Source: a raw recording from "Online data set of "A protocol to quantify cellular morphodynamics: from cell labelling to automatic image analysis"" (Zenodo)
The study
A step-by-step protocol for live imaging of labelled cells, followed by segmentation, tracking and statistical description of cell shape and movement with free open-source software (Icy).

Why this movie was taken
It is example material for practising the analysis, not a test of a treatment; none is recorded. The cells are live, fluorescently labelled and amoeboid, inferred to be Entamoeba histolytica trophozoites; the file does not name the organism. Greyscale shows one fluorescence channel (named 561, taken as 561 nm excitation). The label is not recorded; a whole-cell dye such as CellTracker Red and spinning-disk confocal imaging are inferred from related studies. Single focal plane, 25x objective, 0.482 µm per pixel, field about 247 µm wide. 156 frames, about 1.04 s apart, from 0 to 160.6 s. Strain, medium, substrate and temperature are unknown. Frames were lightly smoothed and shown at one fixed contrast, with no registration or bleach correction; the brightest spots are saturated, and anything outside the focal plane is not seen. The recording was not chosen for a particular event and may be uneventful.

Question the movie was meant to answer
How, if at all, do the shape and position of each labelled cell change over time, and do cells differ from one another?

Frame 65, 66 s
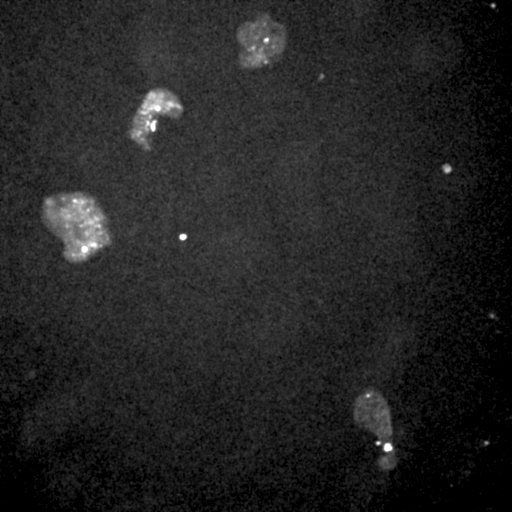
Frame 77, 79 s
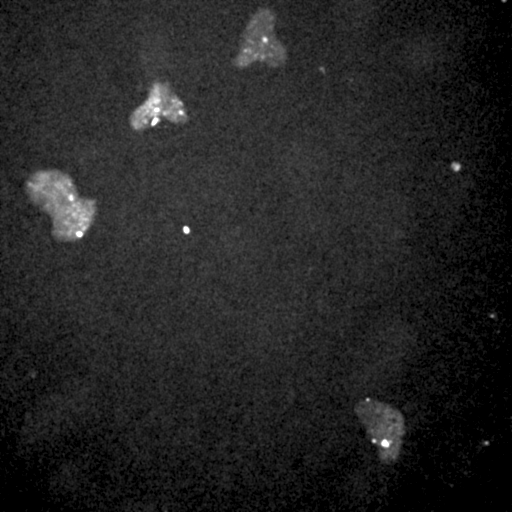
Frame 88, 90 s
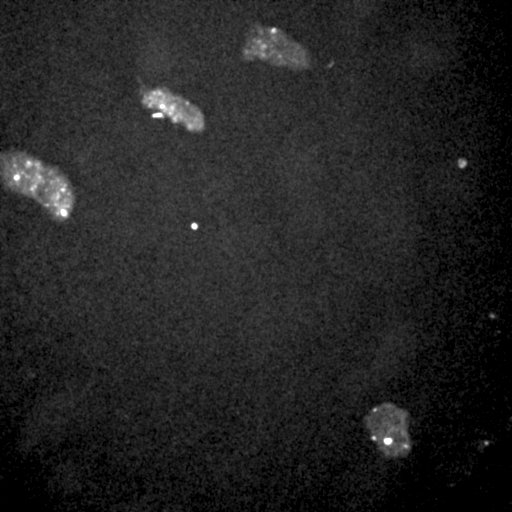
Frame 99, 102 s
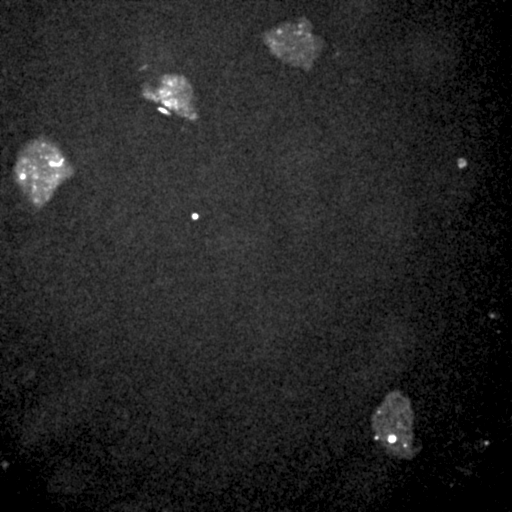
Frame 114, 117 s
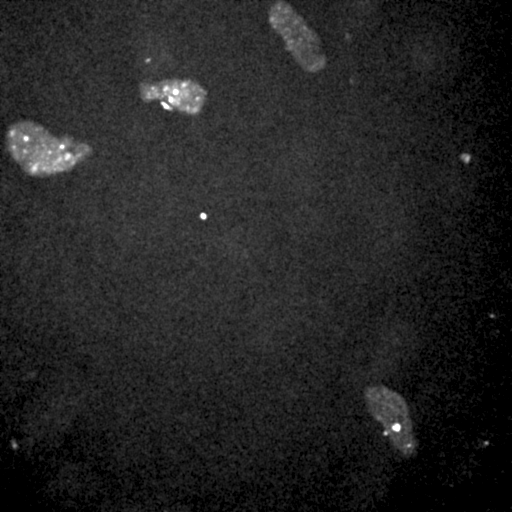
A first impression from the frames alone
A vesicle traces an arc, then a hook, within single exposures while another vesicle barely moves. Seen: a curved streak lies in the cell body at about 96 s as a lobe opens, bright vesicles are compact at 101 s, and a hook-shaped streak appears at 102 s beside a new corner; the other bright vesicle hardly moves. Inference: the streaks are motion blur of a large vesicle in brief, local, turning jets of endoplasm through mostly still cytoplasm. The hook suggests flow that turns within about a second rather than a straight push from the rear. It is not proven that both streaks are the same vesicle. Local jets bear on whether pressure equalises quickly across the cell.

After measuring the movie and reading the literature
Amoeba vesicle smeared by fast internal motion
In one amoeba in this movie, and one in a second movie, bright vesicles moved so far within single frames of about one second that they were recorded as curved or hooked streaks while new lobes opened, as expected if flowing cytoplasm carried them, though the flow itself was not measured.

As one amoeba opens new lobes, a vesicle inside it moves fast enough to smear. It leaves the former rear, is drawn into a streak (frames 93-94) and an arc (95), and is a compact spot again at 96-98. As a second lobe opens it makes a hook (99) and a short curve (100), and ends on that lobe's flank (101). Fitted streak ends meet the next frame's start within about 3 px, and a spot is present in every frame between, so this is very probably one vesicle, which the first reader left open. Fitted brightness is not constant across these frames; saturation and focus may explain that but it counts against a firm identity.

The arc is 10-13 um long (shorter at a high threshold), the hook about 7 um with a turn near 80 degrees. A second vesicle near the margin shifts at most ~2.4 px per frame and fixed spots stay put, so neither a stage jolt nor whole-cell motion explains the streaks. Smoothing cannot make them; they are averaging within the exposure.

How general is it? Obvious long streaks occur in 2 of 9 tracked cells, one per movie. In the second movie's cell some reach about 20 um; in frame 11 two streaks run towards a lobe, and in frames 15-18 a vesicle enters a bleb and returns along its flank.

The timing with lobes is suggestive, not established. In the second movie's cell 8 of 9 streak frames lie within a frame of a lobe bout, but lobes are frequent and the stricter test gives p=0.217; a looser one gave 0.018. In the main cell neither test is significant (0.31, 0.23), and only 2 of 6 bouts have a flagged streak. The first lobe's edge gain peaks one frame before the longest streak.

Motion blur is therefore well supported. Passive carriage by streaming is likely but inferred. 'Local jets through mostly still cytoplasm' is untested, since flow mapping fails where motion is fast and granule texture is inconclusive. Pressure was not measured.

The record mentions no internal flow; the protocol paper was not found in PMC. BioFlow (PMC5569094) already reports, in E. histolytica, streaming into blebs with maxima of 9.2 +/- 3.8 um/s, a no-slip profile and paired vortices, which would give a fast, curving vesicle in the middle and a slow one at the edge. What is left is a direct single-vesicle path and a warning that one-second frames smear cell contents. The organism is inferred by the record.

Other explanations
1. Tubular, stretching or merging vesicles: about 0.05. For: flux differs between frames. Against: compact in adjoining frames, streak ends meet the next spot. Test needed, faster imaging, cannot be run here.
2. Two different vesicles: about 0.04. Against: a spot is present in each of frames 96, 97, 98. For: flux mismatch between 95-98 and 99.
3. Stage jolt or focus change: under 0.02. Against: fixed spots and B not smeared in the same frames.
4. Motor-driven transport: about 0.1. For: not directly tested, and timing statistics are weak. Against: up to ~20 um in a frame in movie 2, two objects moving together.
5. Slow pressure equalisation making a truly local jet: about 0.1; cannot be separated from viscous flow that is fast in the middle and slow at the wall.
6. Whole-cell translation or rotation as sole cause: rejected, A and B differ about tenfold.
Data handling: each PNG is one recorded frame of a single plane, not a projection or time average by the record. Light smoothing (0.8 px) and saturation widen spots but cannot make a 20 px curve. The streak is itself averaging over the camera exposure. Averaging of raw frames before saving cannot be excluded, and a path out of the focal plane would look shorter.

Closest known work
PMC5569094 (BioFlow; opened), nearest: E. histolytica, Icy software. From labelled actin and optical flow it reports streaming into expanding blebs, maximum intracellular speed 9.2 +/- 3.8 um/s (20 cells), a Poiseuille-like no-slip profile, two opposite vortices beside the bleb, a 3-5 s flow cycle, and pressure that builds, drops and re-equilibrates. Same: speed range, protrusion, fast middle and slow edge, rotation. Different: a smooth model-based field between frames that neglects vesicles. Left as new: single vesicle paths written directly as blur in 2 of 9 tracked cells, some ~20 um in a frame.
PMC13008352 (opened): pressure gradients sustained in mammalian cells; bears on the pressure idea only.
PMC10217974 (opened): E. histolytica motility; no internal flow in the passages read. PMC5986921 (opened): no match for bleb, streaming, pressure or endoplasm.
PMC5155589 (abstract opening only): superdiffusive particle motion in Acanthamoeba; different organism and measure.

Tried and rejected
Streak-versus-lobe test, two detectors. Looser: main cell p=0.31, other-movie cell p=0.018. Stricter, excluding objects that stay bright in neighbouring frames: main cell p=0.228, other-movie cell p=0.217. It also flags two granule-rich cells (main top-left, 17 frames, p=0.007; other-movie central, 5 frames, p=0.016), where no lobe bout exceeds 10% of area and flags were not verified as real streaks, so these are not counted either way. A sheet of the second movie shows obvious long streaks in one cell only.
Flux as identity test: inconsistent. Block matching: fails in the fast zone. Structure tensor: inconclusive. Turn angles fitted to compact spots are meaningless. Two scripts returned no output and one stopped early. Skeleton of movie 2 frame 15 caught only part of the streak. Frames 54 and 59-61 of the main movie, flagged by the detector, look like granule chains or short blurs.

